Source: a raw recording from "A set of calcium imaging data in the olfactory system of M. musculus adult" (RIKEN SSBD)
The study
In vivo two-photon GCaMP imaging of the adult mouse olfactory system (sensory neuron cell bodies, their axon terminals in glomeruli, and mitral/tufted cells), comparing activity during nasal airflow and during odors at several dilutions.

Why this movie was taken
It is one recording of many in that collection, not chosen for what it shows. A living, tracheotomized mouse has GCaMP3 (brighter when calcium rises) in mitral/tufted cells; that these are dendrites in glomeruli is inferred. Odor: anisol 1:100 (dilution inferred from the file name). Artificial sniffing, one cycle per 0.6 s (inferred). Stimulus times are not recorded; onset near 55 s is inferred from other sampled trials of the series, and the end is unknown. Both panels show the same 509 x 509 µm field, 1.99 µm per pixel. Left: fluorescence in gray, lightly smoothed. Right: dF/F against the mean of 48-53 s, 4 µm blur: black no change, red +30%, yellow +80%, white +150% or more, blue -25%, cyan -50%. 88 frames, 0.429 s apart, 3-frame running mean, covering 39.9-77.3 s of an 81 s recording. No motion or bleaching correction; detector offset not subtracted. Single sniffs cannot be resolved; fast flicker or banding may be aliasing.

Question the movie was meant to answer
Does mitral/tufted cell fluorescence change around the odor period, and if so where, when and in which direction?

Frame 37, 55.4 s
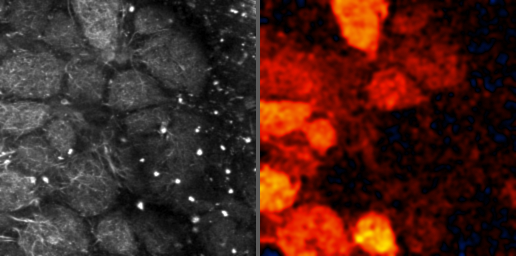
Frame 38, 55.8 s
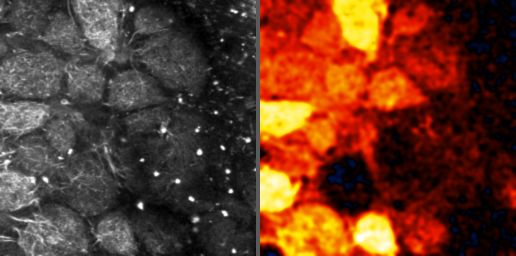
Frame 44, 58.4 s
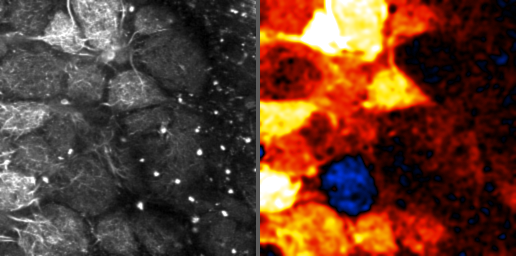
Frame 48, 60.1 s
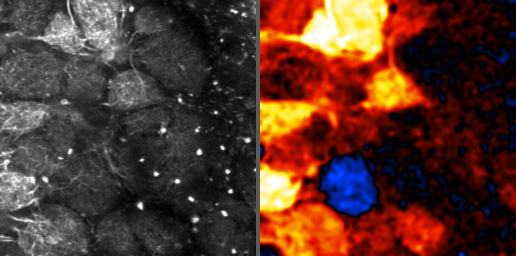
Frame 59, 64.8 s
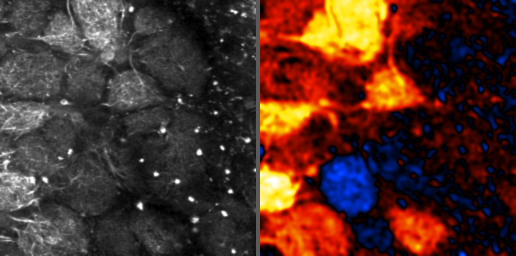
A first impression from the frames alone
Two-phase response: excited by odor, collapsed at offset, then reactivated for at least 8 s together with a neighbouring cell-like body. Seen: the tufts respond strongly during odor, fall to about +15% near 68.3 s, rise again from about 69 s and are near +60% when the movie ends. A compact body at the border and a nearby patch fall and return with them. The notes report the tuft reactivation in a repeat trial. Known: external tufted cells can burst intrinsically. Inference: post-inhibitory rebound, recovered airflow drive or recurrent excitation could sustain the second phase. The dip separates it from simple slow decay.

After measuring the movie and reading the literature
Odor-excited glomerulus switches off, then reactivates sniff by sniff
In one mouse's smell center, one cluster of nerve-cell branches and a nearby cell body responded to an odor, dropped almost to rest about when the odor seemed to stop, then became active again for at least eight seconds, pulsing in step with the artificial sniffing in both of two trials.

The two-phase response is real in 2 of 2 trials of one mouse. Its cause, and whether it is locked to odor offset, could not be tested: there is no clean-air trial, odor sensor, airflow-off control or second odor duration.

In the glomerulus cut by the left edge, dendritic fluorescence jumps to about +200% at odor onset, settles near +96%, falls to +20% at 68.3 s and climbs again to about +80%, where it remains when the movie ends. A compact body at its border falls to +14% and then rises above its odor plateau, to +120%. A nearby patch follows more weakly, especially in trial 7. Drift is at most a quarter pixel.

The pattern is uncommon in this field. Of 7 regions still excited just before offset, the edge glomerulus alone dips and returns. A second glomerulus, near the bottom, also has two phases but had already fallen to baseline during odor, making 2 of 13 regions. The patch looks like part of a curved process and may not be a separate cell.

What drives the second phase? Artificial sniffs every 0.6 s, sampled every 0.429 s, should appear as a 0.665 Hz ripple. In the edge tufts it is 0.007-0.010 before odor, 0.060-0.067 during odor and 0.056-0.065 in the second phase, with phase shifted about 20 degrees. The ripple shifts between trials by 40-59 degrees in edge, body and patch, close to the 36-50 degrees of five ordinary responders during odor, as a shared sniff clock would produce. Those five fall to 0.005-0.015 after odor.

Some measurements weaken this. The baseline ripple is small but significant, so my first claim that it was absent is withdrawn, and airflow drive is a stronger rival than I had thought. The ordinary responders' small remaining ripples are also significant. Body and patch ripple only marginally in trial 8.

So a sniff-coupled component is seen in the second phase; a purely free-running burst is unlikely for the tufts. Lingering odor or increased airflow sensitivity, after a brief inhibition or adaptation, is my inference. Release from inhibition that re-opens sensory input remains a serious rival, and a persistent intrinsic component is not excluded. The body's identity as an external tufted cell is unproven.

The source paper could not be read. The nearest opened paper, PMC13066794, reports persistent post-odor activity in mitral/tufted glomeruli, in ensembles largely separate from ON ones. What may be new is one ON glomerulus that switches off and back on with sniff coupling: a new case of a known kind.

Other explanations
1. Purely intrinsic bursting or recurrent excitation, free of sniffing (about 8%). For: external tufted cells can burst (established knowledge); long persistence; marginal body ripple in trial 8. Against: sniff-alias ripple in edge tufts in 2 of 2 trials. A persistent component under the ripple is not excluded.
2. Post-inhibitory rebound or release from lateral inhibition that re-opens sniff-driven input (about 17%). For: glomerulus (118,232) is below baseline before offset and then rises to about +100%; (155,235) peaks at 67.8 s and declines as these rise. Against simple rebound at the edge glomerulus: it was excited, not suppressed, during odor, and at least 8 s is long (inference).
3. Mere return of the ordinary pre-odor airflow drive (about 8%, raised because baseline ripple exists). For: ripple of 0.007-0.010 before odor. Against: the second-phase ripple is 6-8 times larger and mean signal is +72-76%. Increased airflow gain is kept within the best explanation.
4. Onset-locked slow dynamics: untested. The dip coincides with the fall of several glomeruli at 67-68 s, but there is one odor duration only.
5. Artefact (about 2%): drift at most 0.25 px, stable reference cell, opposite neighbours, replication. A flicker of laser or scanner would affect all regions; the reference cell ripples at only 0.002-0.004.

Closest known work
Nearest opened: PMC13066794 (passages). Same: awake mouse M/T glomerular dendrites with persistent post-odor activity; it suggests OFF responses may come from release of odor-evoked inhibition. Different: its ON and OFF ensembles are nearly mutually exclusive, whereas here one glomerulus is ON, dips, and is ON again. Left as possibly new: that sequence in one ON glomerulus, with sniff coupling measured in the second phase.
PMC3578271 (opened, passages): juxtaglomerular OFF cells verified with three odor durations (3% of responding cells, 2% of glomerular regions); transient and OFF-type.
PMC4219419 (opened, passages): no 'off' responses in almost 1000 external tufted cell-odor pairs, occasional in mitral cells. Relevant only if the body here is external tufted, which is unproven.
PMC8059884 (opened, passages): diverse glutamate dynamics in glomeruli, including slow return after offset; no dip and second phase seen in those passages.
PMC6397952 (opened, passages): M/T cells sensitive to concentration decrements, a possible mechanism.
PMC3761593 (odor afterimage): cited in a check, not readable.

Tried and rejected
Slow indicator decay: rejected, the main-movie signal rises again by 16-24 baseline SD. Motion, repeated frames, saturation: rejected.

Processing: the 3-frame mean keeps only about 18% of a 0.665 Hz ripple (calculated) and blurs the dip, so it should weaken rather than create these features; the red-noise null included this averaging. Spatial blur could mix neighbours, but rings change less. dF/F scaling cannot create a second rise; this analysis used the gray panel. The excerpt ends at 77.3 of 81 s, so duration is a lower bound. Single-plane imaging: a process above or below could contribute.

Neuropil spill: rejected for the body; a small share remains possible for the patch. Patch as an independent cell: not supported. Wholly intrinsic second phase in the tufts: disfavoured. Absence of sniff ripple in baseline: my earlier claim, withdrawn after a check. White-noise p-values were replaced by a red-noise null, which is itself a chosen model. Regions were hand-placed and not exhaustive. No searches remained for a query on persistent discharge.

